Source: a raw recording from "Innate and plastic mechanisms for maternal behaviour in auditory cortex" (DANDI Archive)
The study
Mouse pups away from the nest emit ultrasonic distress calls, and virgin females can learn to retrieve them while co-housed with a mother and litter. The authors image excitatory or inhibitory neurons in female auditory cortex during tones, pup calls and calls morphed in tempo, to ask how much call sensitivity is innate and how experience and oxytocin shape it.

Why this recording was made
It belongs to a series on virgin female NV43 (C57BL/6), tested for retrieval every 12 h and imaged at baseline, 24 h before first retrieval, at first retrieval and 24 h after. This is the 24-h-before session, when she was still classed as naive. Morphed calls with changed inter-syllable intervals were played; the session label includes j3a, listed as a non-prototypical call. Sound times are not stored. One grey panel shows a calcium indicator (type not recorded) in excitatory neurons in vivo; cells brighten as calcium rises with firing. The clip is 59.14 s, 232 frames about 0.26 s apart, from raw frames 1275-1508 of 2020. A 3-frame running mean (0.8 s) and slight smoothing blur fast events; contrast is fixed; motion and bleaching are uncorrected. Scale is unknown; orientation may be rotated or mirrored.

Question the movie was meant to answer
Which excitatory cells change brightness while morphed calls are played, when, and how strongly? Without sound times, changes cannot be tied to individual calls.

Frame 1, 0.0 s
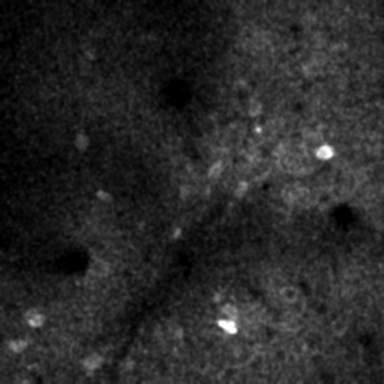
Excitatory neurons of a naive virgin's auditory cortex, probably in layer 2/3, sit here in a mesh of dendrites and axons threaded by blood vessels. When such a cell spikes, voltage-gated channels admit calcium, the indicator binds it and the soma brightens, then dims over a second or so as calcium is pumped out. In mouse auditory cortex generally, sound-evoked firing is sparse, held down by local inhibition. The session asks which of these cells respond to pup calls with altered syllable timing before she begins retrieving, a baseline for changes that co-housing and oxytocin may bring.

At this moment most of the population looks quiet: somata barely exceed the diffuse neuropil, and one near the lower bright pair is a faint ring around a dark nucleus, as expected of a healthy cell whose indicator stays in the cytoplasm. Two compact bodies are far brighter, one of them touching a dimmer neighbour. They could be firing, or could hold steady high indicator or calcium, as overfilled or unhealthy cells do; one frame cannot decide. Vessels carry no indicator, so they probably account for the round voids, while the broad dark diagonal band is probably the shadow of a vessel above, making cells beneath it look falsely silent.

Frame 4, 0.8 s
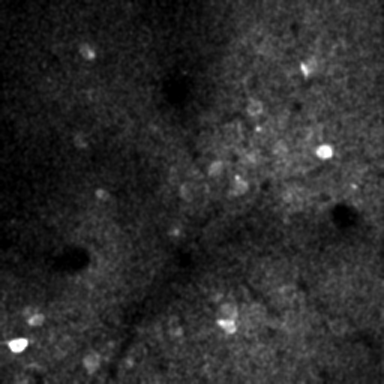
A neuron at the lower-left edge of the tissue has probably just fired a burst of spikes. Its soma was dim, then brightened steeply within about half a second, while the cell just above it did not brighten. Calcium first made the cytoplasm stand out as a ring around a dark nucleus, as in a healthy cell, before the signal neared the top of the display range. The averaging stretches this rise, so the true onset was probably sharper.

Two other cells, one far across the tissue on the same side and one in the brighter region opposite, gained signal over the same interval, the latter mainly along one edge. Scattered neurons may share sensory or spontaneous input, but without sound times a call response cannot be claimed. The faint ringed cell faded as other outlines sharpened, so a small focus shift may explain the weaker changes. The upper of the two original bright bodies stays high, which favours sustained calcium or heavy indicator loading over a brief transient.

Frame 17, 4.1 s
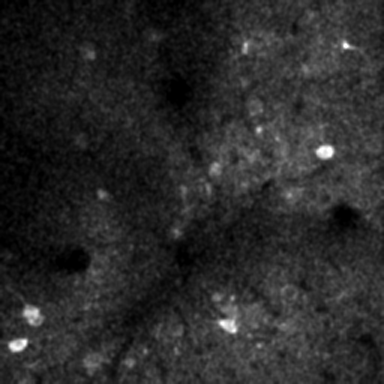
Activity is passing from one small set of neurons to another, with most of the population still quiet. The lower-left edge cell peaks near 1.3 s and then dims slowly, staying well above its surroundings at 4.1 s. Buffered calcium is probably clearing gradually, perhaps topped up by further spikes. The upper-left cell and the edge-lit cell opposite have also faded, so their signals look like transients.

Just above the edge cell, the dimmer member of a touching pair brightens by 4.1 s, and a thin process, probably a dendrite, becomes visible leading away from it. Its neighbour changes less, so the two probably receive different drive. Toward the upper right, two small elongated sources appear, one near 3.6 s and another, with a tapering process, strongest at 4.1 s. These may be dendrites or grazed somata.

The lower bright cell loses more than half of its signal by 2.3 s, climbs back almost to its starting level by 3.1 s and then declines again. A fast rise between two slow falls is what a fresh burst gives. The tissue moves slightly near 2.5-3 s, so focus may add to the rise, but the cell stays bright after the tissue is back in place, and its ringed partner does not brighten with it. The brightest cell near the vessel still barely changes, supporting a sustained high signal.

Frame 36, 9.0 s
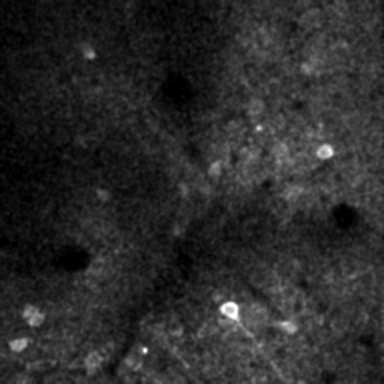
Firing has moved between neighbouring excitatory neurons. The lower bright cell loses most of its signal by 6.7 s and nearly all of it by 9.0 s. Between 8.4 and 9.0 s, the dim partner touching it lights up as a sharp ring around a darker nucleus, while the first cell stays quiet. Calcium also fills a long thin process, probably a dendrite, as expected if a spike burst spreads back into it. Nearby cells and vessels hold their places, so focus drift is unlikely. An elongated cell to its right and a small bright spot nearer the diagonal shadow brighten in the same half second, perhaps through shared input.

Earlier, the upper-left cell fired again, peaking near 5.6 s, and a cell toward the upper right rose steeply to a peak near 5.1 s. Both fall by half in roughly a second and a half and then tail off, as expected when spiking stops and buffered calcium is pumped out. The dimmer member of the pair above the edge cell has a second, weaker transient near 8.2 s.

The bright cell near the vessel dims by about a third and now shows its nucleus, so my earlier reading of sustained calcium or heavy loading looks wrong for both original bright cells; slow recovery from firing fits better.

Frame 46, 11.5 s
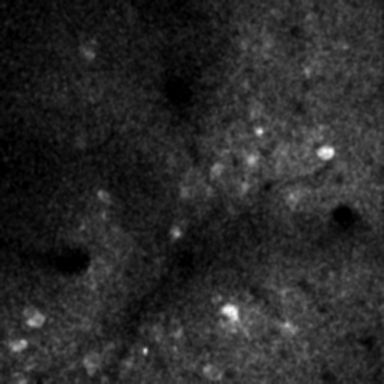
A second local group of excitatory neurons fires while the neurons below pause between two bursts. In the brighter tissue across the diagonal shadow, a soma that was barely visible at 9.0 s rises from 9.5 s, peaks near 10.2 s with a short process, probably a dendrite, and is dim by 11.5 s. The neuron just below it rises more weakly, strongest near 10.8 s, perhaps through shared input. Such brief, unequal transients fit short bursts of different spike number. A small cell beside the shadow brightens over the same period but holds its signal.

The lower ringed neuron grows brighter until about 9.5 s, dims to a trough near 10.5 s and is rising again by 11.0 s. Its process dims faster: by 10.2 s it has lost about two thirds of its signal while the soma has lost little more than a third, and the tissue is still. Quicker calcium clearance in the thin branch fits this. The elongated cell to its right and the distant bright spot fall and then recover with it, reaching their low points near 10.8 s. A second burst shared by these sources is likelier than refocusing, although the tissue does shift briefly near 11.5 s.

The cell near the vessel brightens by about a third between 8.7 and 9.7 s and loses its dark nucleus again. The tissue is still then, so renewed firing is likelier than refocusing, and my reading of slow recovery was too simple.

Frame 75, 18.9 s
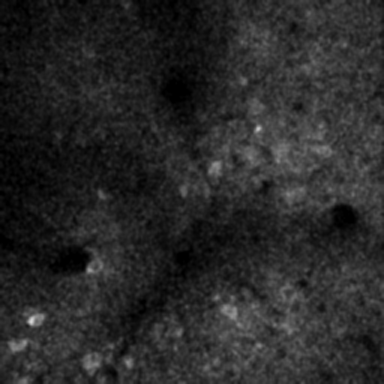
The two strongest calcium signals run down, leaving the population quieter. The bright ringed neuron toward the upper right, above the right-hand vessel, dims from 11.5 s, shows a dark nucleus by 15.4 s and is barely above the neuropil at 18.9 s. This fall, with surrounding vessels in place, argues against fixed heavy loading and fits slow recovery from firing. The bright soma of the lower pair completes its second burst, peaking near 12.4 s with its process and the elongated cell to its right alight again, then dims over about six seconds. It takes about 1.5 s to fall by half, so my opening estimate of a second or so for the whole decay was too short. In mouse motor cortex a virally expressed GCaMP6s signal halves in about 1.8 s (PMC4177405), so indicator kinetics alone could explain this, though the indicator here is not recorded. The small cell beside the diagonal shadow loses most of its signal by 12.8 s.

Between 17.7 and 18.9 s, a previously indistinct neuron touching the left vessel brightens as a ring around its nucleus, possibly a fresh burst. An upper member of the lower-left group sharpens too, so slight refocusing may contribute.

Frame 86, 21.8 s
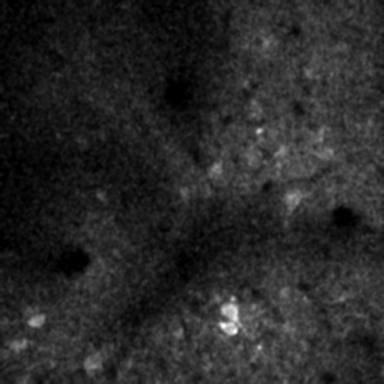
The touching pair of neurons below the diagonal shadow fires again, this time one cell after the other. The upper cell stays a faint ring until 21.0 s, brightens clearly around its nucleus by 21.2 s while the tissue is still, and is brighter still at 21.8 s. Its lower partner is still dim at 21.2 s but becomes as bright within the next half second, and a thin process, probably a dendrite, shows beside them. The stagger could reflect shared input with different thresholds or one cell exciting the other; blurred calcium signals cannot separate these. The lower cell's rise also coincides with a brief movement of the whole tissue that begins at 21.5 s, so its exact onset is uncertain.

Over the same last half second a neuron near the right-hand vessel comes into view with a tapering process. It is not the bright ringed cell of the opening seconds, which lies farther up and is now near its dimmest. Its signal grows as the tissue moves, so a changed plane could explain it as well as firing. Small spots beside and to the right of the pair appear in the same way.

The cell on the left vessel largely fades by 19.5 s, much faster than the earlier decays, so focus movement probably contributed to what I called a possible fresh burst.

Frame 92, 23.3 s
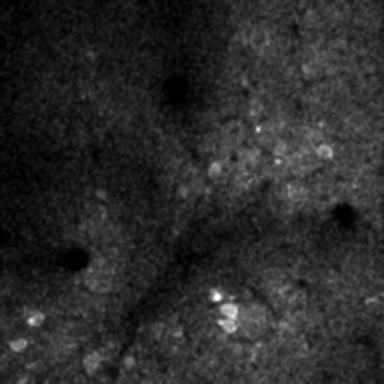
The touching pair passes its peak, and calcium rises in a third excitatory element beside it. The lower partner overtakes the upper and is brightest around 22.0-22.3 s, then loses half of its signal by 23.3 s. The upper cell peaks later, near 22.8 s, and falls by roughly a third. Both stay clearly bright after the tissue has settled back by about 22.6 s, so their firing is real even though movement overlapped its start. Just above them, on the side of the diagonal shadow, a compact source stays faint until 22.8 s, then brightens steeply within half a second while the pair declines and the tissue is still. It looks smaller than a soma, so it may be a grazed cell or a dendrite; delayed local excitation or independent input could drive it.

The neuron near the right-hand vessel and the small spots beside the pair fade as the tissue returns, which makes a passing change of plane the likelier cause of their appearance. The pair's thin process disappears, and large faint somata beside the pair and next to the left vessel become discernible, so the plane has not fully returned. The sharper ringed neuron toward the upper right is therefore weak evidence of firing.

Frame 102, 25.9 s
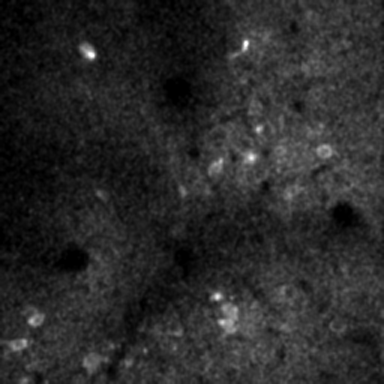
Three well-separated excitatory neurons or parts of neurons become active in turn while the lower group runs down. Across the diagonal shadow, a barely distinguishable cell brightens steeply by 23.8 s and peaks near 24.1 s, with thin processes radiating from it. These are probably dendrites filled with calcium as spikes spread back from the soma. They fade by 25.1 s while the soma dims more slowly; thin dendrites generally clear calcium faster because they have more membrane per volume, though slight refocusing could add to the loss.

The upper-left cell, faint at 24.1 s, is bright by 24.6 s and stays so through 25.9 s, suggesting continued spiking or slow clearance. An elongated source with a bent process, near the top of the brighter tissue, appears at 24.6 s, is strong by 25.1 s and also persists. Their spacing and the quiet cells between favour separate or selective shared input over a wave through neighbouring tissue.

The touching pair and its compact companion dim gradually, as expected when firing tapers.

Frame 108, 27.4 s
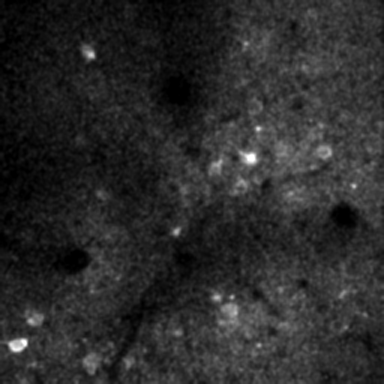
Three distant excitatory neurons fire again as the previous active set winds down. The upper-left cell has a second peak near 26.3 s before it dims. The neuron across the diagonal shadow, probably the one that peaked near 24.1 s, brightens from 26.6 s and is near the top of the display range by 27.1 s. A short process, probably a proximal dendrite, shows beside it. The lower-left edge cell, which was active at the start, begins to rise gradually from about 26 s and then steeply after 26.9 s, still climbing at 27.4 s while the cell just above it does not follow. A slow ramp and then a steep rise fits scattered spikes followed by a burst. The close timing of these cells could reflect shared input or chance.

The bent process at the top fades within about half a second. The ringed neuron toward the upper right blurs and then sharpens, pointing to a brief focus shift, but the process does not return, so calcium clearance probably contributed. The lower member of the touching pair also dims. Small sources near the shadow and right-hand vessel, and a faint ring below the active neuron, appear only after 26.9 s and could be either activity or refocusing.

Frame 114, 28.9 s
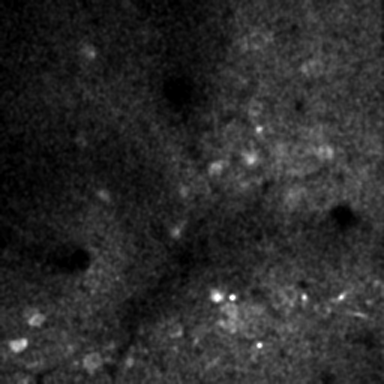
A set of small processes below the diagonal shadow becomes active while two somatic bursts elsewhere wind down. The neuron across the diagonal shadow dims most by 28.2 s, while the lower-left edge cell holds until about 27.9 s and then declines. The small cell beside the shadow peaks near 27.9 s and fades within a second.

Below the shadow, several round spots and short threads brighten from about 27.4 s and remain at 28.9 s. They are probably dendrites, the spots being ones that cross the image plane steeply. They rise almost together, which would fit branches of one neuron or dendrites sharing input. The ringed neuron toward the upper right blurs, so refocusing may contribute, though two spots near the left vessel come and go by 28.7 s, unlike these.

The compact source above the touching pair brightens steeply between 28.7 and 28.9 s while the pair stays dim. That weakens my earlier idea that delayed excitation from the pair drives it; independent input fits better.

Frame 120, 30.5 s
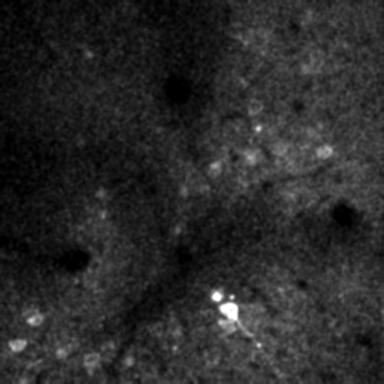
The touching pair of neurons fires again in the reverse order. The lower cell brightens first, between 28.9 and 29.4 s, and dims after about 30.0 s. The upper cell becomes a clear ring by 30.0 s, then rises so steeply that by 30.5 s the signal fills its soma and hides the nucleus. A long process, probably a dendrite, lights up from it by 30.2 s, as expected if a strong spike burst spreads back from the soma. At 21 s the upper cell led, so a fixed drive from upper to lower is unlikely; shared input with variable timing fits better.

The compact source brightened just before the pair this time and stays bright, so my claim that it is independent was too strong.

The spots and threads to the right fade by 30.2 s as dark vessel lines and a ringed cell sharpen, so refocusing probably adds to calcium clearance. The spot lying along the new process dims while the upper soma brightens, so it may belong to another neuron.

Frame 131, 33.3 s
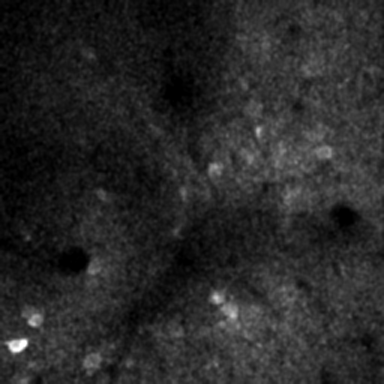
The touching pair winds down after its strong burst, while the lower-left edge neuron begins another. The upper cell of the pair dims steadily, leaving a modest patch by 33.3 s. Its long process is fainter by 31.0 s and almost gone by 31.5 s: at 31.2 s it has lost most of its signal while the soma still keeps about 70 percent, and the tissue is still. This is the same order seen in the radiating cell at 25 s, and fits quicker calcium clearance from thin dendrites, with little refilling once spiking tapers. The compact source beside the pair holds near its peak until about 31 s and then falls at a similar rate, so its burst probably ends a little later.

The edge neuron stays at a low level until about 32.6 s, then jumps close to the top of the display range by 33.3 s, with a short process now visible. The cell just above it hardly changes, so a fresh burst is likelier than refocusing.

Across the diagonal shadow, one soma brightens along an edge near 31.5-31.7 s and soon fades. A cell beside the left vessel reappears by 33.3 s as other outlines change, so that is probably a focus shift.

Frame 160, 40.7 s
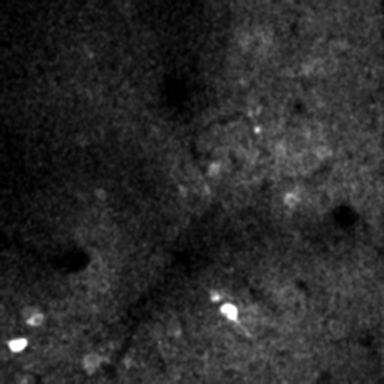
Calcium signals recur in a familiar set of processes below the diagonal shadow, and then one soma of the touching pair fires strongly. From 35.5 s a sharp spot beside the compact source, other spots farther right and a short thread brighten together, and the compact source rises with them. The farther spots are largely gone by 38.1 s. Their return as the same group makes branches of one out-of-plane neuron, or dendrites sharing input, likelier than the refocusing I suspected near 28 s. Focus is not excluded, because the ringed neuron toward the upper right roughly doubles its signal as a sharp ring by 35.3-35.6 s and blurs by about 37 s; this could be a short burst or a passing change of plane.

The compact source stays bright while the pair is dim. The upper cell of the pair becomes a ring by 38.1 s and jumps to saturation between 39.4 and 39.9 s, with a long dendrite-like process alight, as the source weakens. This favours partly separate drive. The far part of that process is already lost by 40.5 s, with the tissue still. A neuron near the right-hand vessel appears as a ring at 40.7 s.

The lower-left edge neuron dips near 34.1 s, just as the whole tissue moves briefly, so the dip is probably not a pause in firing. It then saturates and stays high with only a small trough near 37.6 s, probably through repeated bursts. A small elongated cell on the brighter side of the shadow appears during that movement, but also brightens near 37.6 s in nearly still tissue, when the bent process near the top returns as well; there firing is likely.

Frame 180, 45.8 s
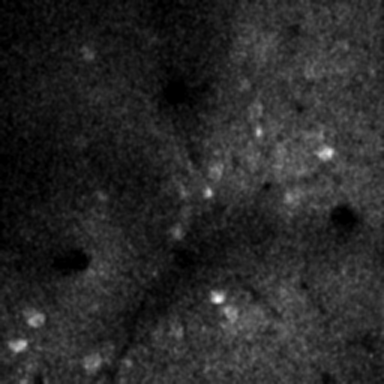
The touching pair winds down while its compact neighbour starts its own burst. The upper cell falls from saturation to a clear ring by 42.5 s and keeps fading to a modest patch at 45.8 s; what was left of its probable dendrite is almost lost by 41.0 s, again ahead of the soma. The compact source weakens until about 43.0 s, then jumps within half a second and is brightest around 44.0 s as the pair declines. The tissue is still at that time and the courses are opposite, so neither focus nor spillover of the pair's light explains it; partly separate drive does.

The neuron near the right-hand vessel brightens to a peak near 41.2 s and is mostly dim by 42.2 s. It peaks just as the whole tissue moves and dims as the tissue returns, as it did near 22 s, so a change of plane may account for much of its apparent pairing with the lower cells. The upper-left cell has a brief transient near 42.3 s, just after that movement. The lower-left edge neuron holds until about 43.3 s, then dims, probably because its repeated bursts stop.

The ringed neuron toward the upper right brightens steadily from about 44.5 s in still tissue, so it is probably firing. It fills in by 45.8 s, when a second movement begins. A small spot on one border of the diagonal shadow brightens by 45.1 s before that movement; another, on the brighter side, appears only with it and is weaker evidence of activity.

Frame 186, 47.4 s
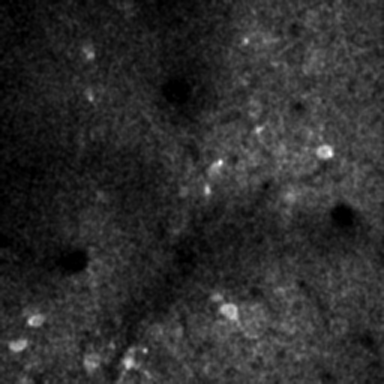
A neuron at the lower end of the diagonal shadow probably fires a burst: its soma brightens from about 46.9 s to 47.4 s, and thin branches, probably dendrites, light up around it, as expected if spikes spread back into them. This rise follows a brief movement of the whole tissue, which is greatest near 46.1 s and over by about 46.8 s, so refocusing alone is a weaker explanation. The surrounding neuropil also brightens by roughly a tenth over the same half second, which could be wider input to the area or a slightly different plane.

The movement complicates the touching pair. One cell, probably the upper, becomes a clear ring with a thin process while the compact source fades, fastest at 46.1-46.6 s. Calcium may rise in one and clear from the other, but a changed plane could produce part of this exchange, so it adds little to the case for separate drive.

The ringed neuron toward the upper right stays bright but regains its dark nucleus, so its earlier filling-in was probably partly focus. The small elongated cell on the brighter side of the shadow, not the one active near 28 s, peaks near 46.3 s in step with the movement, so its brightening is poor evidence of firing. Its upper neighbour brightens at one end by 47.4 s, after the movement, perhaps from a crossing dendrite.

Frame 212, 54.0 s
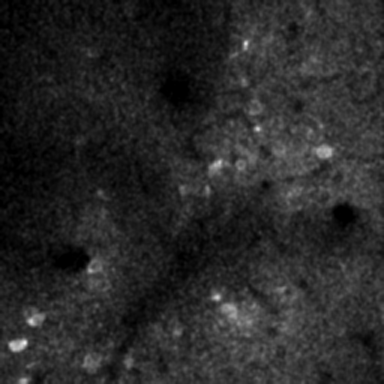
Four separate excitatory sources fire in overlapping bursts while the lower diagonal neuron winds down. That neuron loses its fine branches and most of its soma signal by 49.7 s, so its spiking probably stopped. As it fades, the upper neighbour of the lower-left edge neuron brightens by nearly half around 48.5-49.2 s and then dims again.

At the tissue's lower-left margin, below the edge neuron, a cell that had been dark brightens steeply from 49.4 s, nears the top of the display range by 50.2 s and declines over about five seconds with a second, smaller rise near 52.5 s. This is one of the strongest bursts of the movie, and it leaves the edge neuron just above it unchanged at first.

The ringed neuron toward the upper right brightens strongly by 50.7 s, stays high until about 51.7 s, then fades through 54.0 s. The tissue is almost still, so this clear rise and fall strengthens the case for firing. The compact source jumps between 50.7 and 51.4 s, then dims, while the touching pair stays modest. A burst without a matching change in the pair supports partly separate drive. The edge neuron climbs from about 52 s to a peak near 53.0 s, repeating its earlier bursts; its upper neighbour does not follow.

The bent process near the top returns by 53.0 s, suggesting recurrent activity. The crisper rings by the left vessel and beyond the shadow are probably refocusing.

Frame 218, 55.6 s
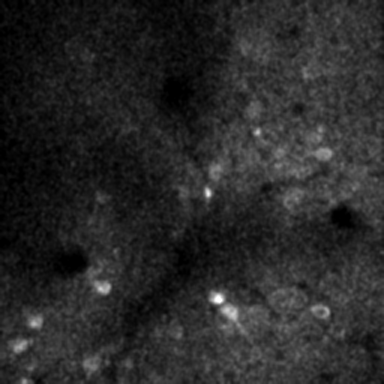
The compact source beside the touching pair fires a burst while the imaged plane shifts through the population, so only some of the other brightening can be read as firing. The source begins to climb at 54.8 s, before the tissue moves sideways, and is near saturation by 55.3 s, rising far more than its surroundings.

From 54.5 to 55.0 s a ringed neuron to the right of the touching pair, another below the left vessel and a large faint profile beside the pair come into view. Meanwhile the ring on the left vessel, the small ring across the diagonal shadow and the bent process near the top fade. The whole tissue then moves together between 55.3 and 55.6 s, the largest movement so far. A similar exchange occurred near 22-23 s.

The small elongated cell on the brighter side of the shadow stays dim until 55.3 s and then more than doubles within one frame. That is exactly when the tissue moves, and it did the same in the movements near 34 and 46 s, so most of this rise is probably the cell entering the plane. The upper cell of the pair sharpens and regains its thin process, but this coincides with the shift and cannot settle whether they share drive. The lower-left edge neuron dims steadily, probably clearing calcium as its burst ends, with some loss from the shift.

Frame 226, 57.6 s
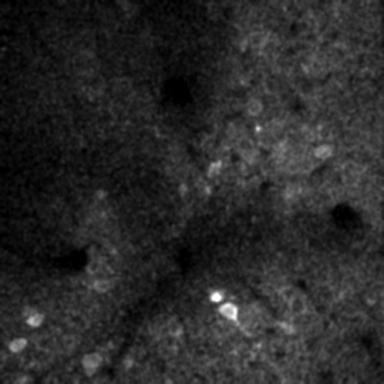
One neuron of the touching pair, probably the upper, fires a fresh burst while its compact neighbour is still active. The soma stays modest until 57.1 s, becomes a clear ring by 57.3 s and is much brighter by 57.6 s, with its probable dendrite visible again. Because the tissue is still and its surroundings change little, calcium entry explains the rise better than refocusing. The compact source dips slightly near 56.1-56.3 s but otherwise stays near saturation. It again became active before the pair, as near 29 s and 36 s; the opposite order near 22 s suggests linked but variably timed drive rather than a fixed chain.

Just before the soma rises, near 57.1 s, the spot at the end of the pair's process, the spot beside the compact source and the processes farther right brighten together, more weakly than near 28 s and 36 s. This third joint appearance favours branches of one neuron or a shared input, and the spots fade again as the upper soma of the pair rises.

Elsewhere, the tissue settles back by about 56.3 s and the small elongated cell beside the shadow dims with it, which supports a change of plane rather than a short burst there. The ringed neuron to the right and the large profile beside the pair disappear in stages. The cell below the left vessel outlasts the movement, staying bright until about 57.1 s, so it may have fired as well.

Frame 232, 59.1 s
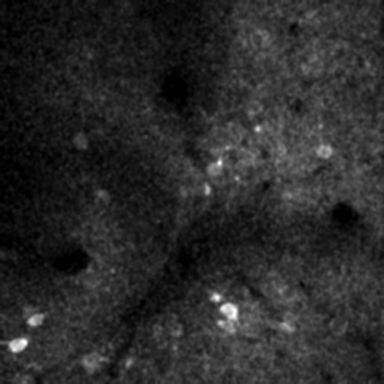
The upper neuron of the touching pair reaches its peak, and the lower one appears after it, as the compact source beside them winds down. The lower partner emerges at 58.1 s, is brightest at 58.4-58.6 s and has lost about half of its signal by 59.1 s. This resembles the upper-first order near 21 s and not the reverse near 29-30 s. However, the lower cell rises while the whole tissue moves and dims as it returns, so its timing and part of its brightness may come from a changed plane. Shared input with variable timing still fits, but this event adds little. The upper cell's probable dendrite also fades during this movement while its soma stays bright, so it is weaker support for faster clearance than the losses near 10 s and 31 s. The elongated cell to the right of the pair brightens with the upper cell from before the movement, as it did near 9 s and 12 s.

The lower-left edge neuron begins another burst, rising from about 58.6 s and showing a short process, probably a dendrite. Its upper neighbour brightens less and sharpens. The small elongated cell beside the shadow peaks near 58.4-58.6 s, again in step with the movement, before one end of its neighbour brightens.

A faint cell in the dim tissue well below the upper-left cell reappears by 59.1 s. The ringed neuron toward the upper right sharpens and the left vessel changes outline, so refocusing could explain that weak rise; the upper-left cell itself stays dark.

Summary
Excitatory neurons in this naive virgin's auditory cortex fire in sparse, scattered bursts: calcium enters with spikes, brightens the soma and sometimes its dendrites, then clears, with short transients falling by half in about 1.3 to 1.8 s. Sparse activity is expected: in awake rats, sounds drive high firing in less than 5% of auditory cortex neurons at any instant (PMC2214813). Two cells bright at 0 s run down, the lower cell of the touching pair by about 9 s and the ringed neuron toward the upper right by 18.9 s, which argues against fixed heavy loading. The ringed neuron brightens again near 35 s, from 45 s, and most clearly near 51 s. The touching pair is the most active group: its lower cell is active near 0, 3, 22 and 29 s, and its upper cell near 9, 12, 22, 30, 40 and 58 s, while its compact neighbour peaks on a partly different schedule. The lower-left edge neuron bursts near 1, 27 and 33 s, stays high from 35 to 43 s, and fires again near 53 and 59 s, without its upper neighbour for the most part. Other cells contribute single or short bursts, such as one across the diagonal shadow near 10, 24 and 27 s, one at the shadow's lower end near 47.6 s and one at the lower-left margin near 50 s. Most neurons stay quiet, and no wave crosses the tissue. The tissue moves briefly near 11.5, 22, 34, 41, 46, 55.6 and 58.4 s. Several apparent transients, notably of a small cell beside the shadow and a neuron near the right-hand vessel, coincide with these movements and may be changes of plane.

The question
The movie answers this partly. Which cells change and roughly when are clear for the strongest sources: compare the ringed neuron at 0, 18.9 and 45.8 s, the compact source at 18.9, 28.9 and 45.8 s, and the pair and edge neuron at 18.9 and 59.1 s. Strength can only be ranked roughly, because bright cells reach the top of the display range, averaging blunts peaks and movement changes brightness. Axial movement is a known source of such changes in awake mice (PMC7318612). Without sound times, none of these bursts can be called a response to morphed calls; spontaneous firing, movement or arousal could produce them. Call selectivity is not answered, nor is any effect of experience, which needs the other sessions.

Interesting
1. The touching pair fires lower-first near 29-30 s, in still tissue, but upper-first near 21 and 58 s, and the compact source rises before the pair near 29 s but after it near 22 s. They may share input with variable timing. Both upper-first events overlap tissue movement just as the lower cell rises, so confidence is moderate for the reversed order and low for the cause. Faster volumetric imaging, or stimulating one cell while recording the other, would test this.

2. Probable dendrites dim before their somata. The clearest cases are the upper cell of the pair near 10 s and 31 s, when the tissue is still: at 31.2 s the soma keeps about 70 percent of its rise and the process has lost most of its own. Near 40 s the soma is too bright for its fall to be seen, and near 59 s the tissue moves. Thin branches may clear calcium faster, since surface-to-volume ratio strongly sets calcium decay (shown for spines against dendrites, PMC2034355), or back-propagating spikes may fail as firing continues. Confidence is moderate to high for the order and low for the cause. Line scans along soma and dendrite, ideally with simultaneous electrical recording, would separate these.

3. Round spots and threads below the diagonal shadow brighten together near 28 s, near 36 s and more weakly near 57 s. Four spots follow each other closely through the whole movie (correlations 0.83 to 0.92) but follow the compact source and the pair only weakly or not at all. They could be branches of one out-of-plane neuron, or several dendrites sharing input. Confidence is moderate that they are one functional group. A structural stack to trace the branches, with multi-plane imaging, would decide.

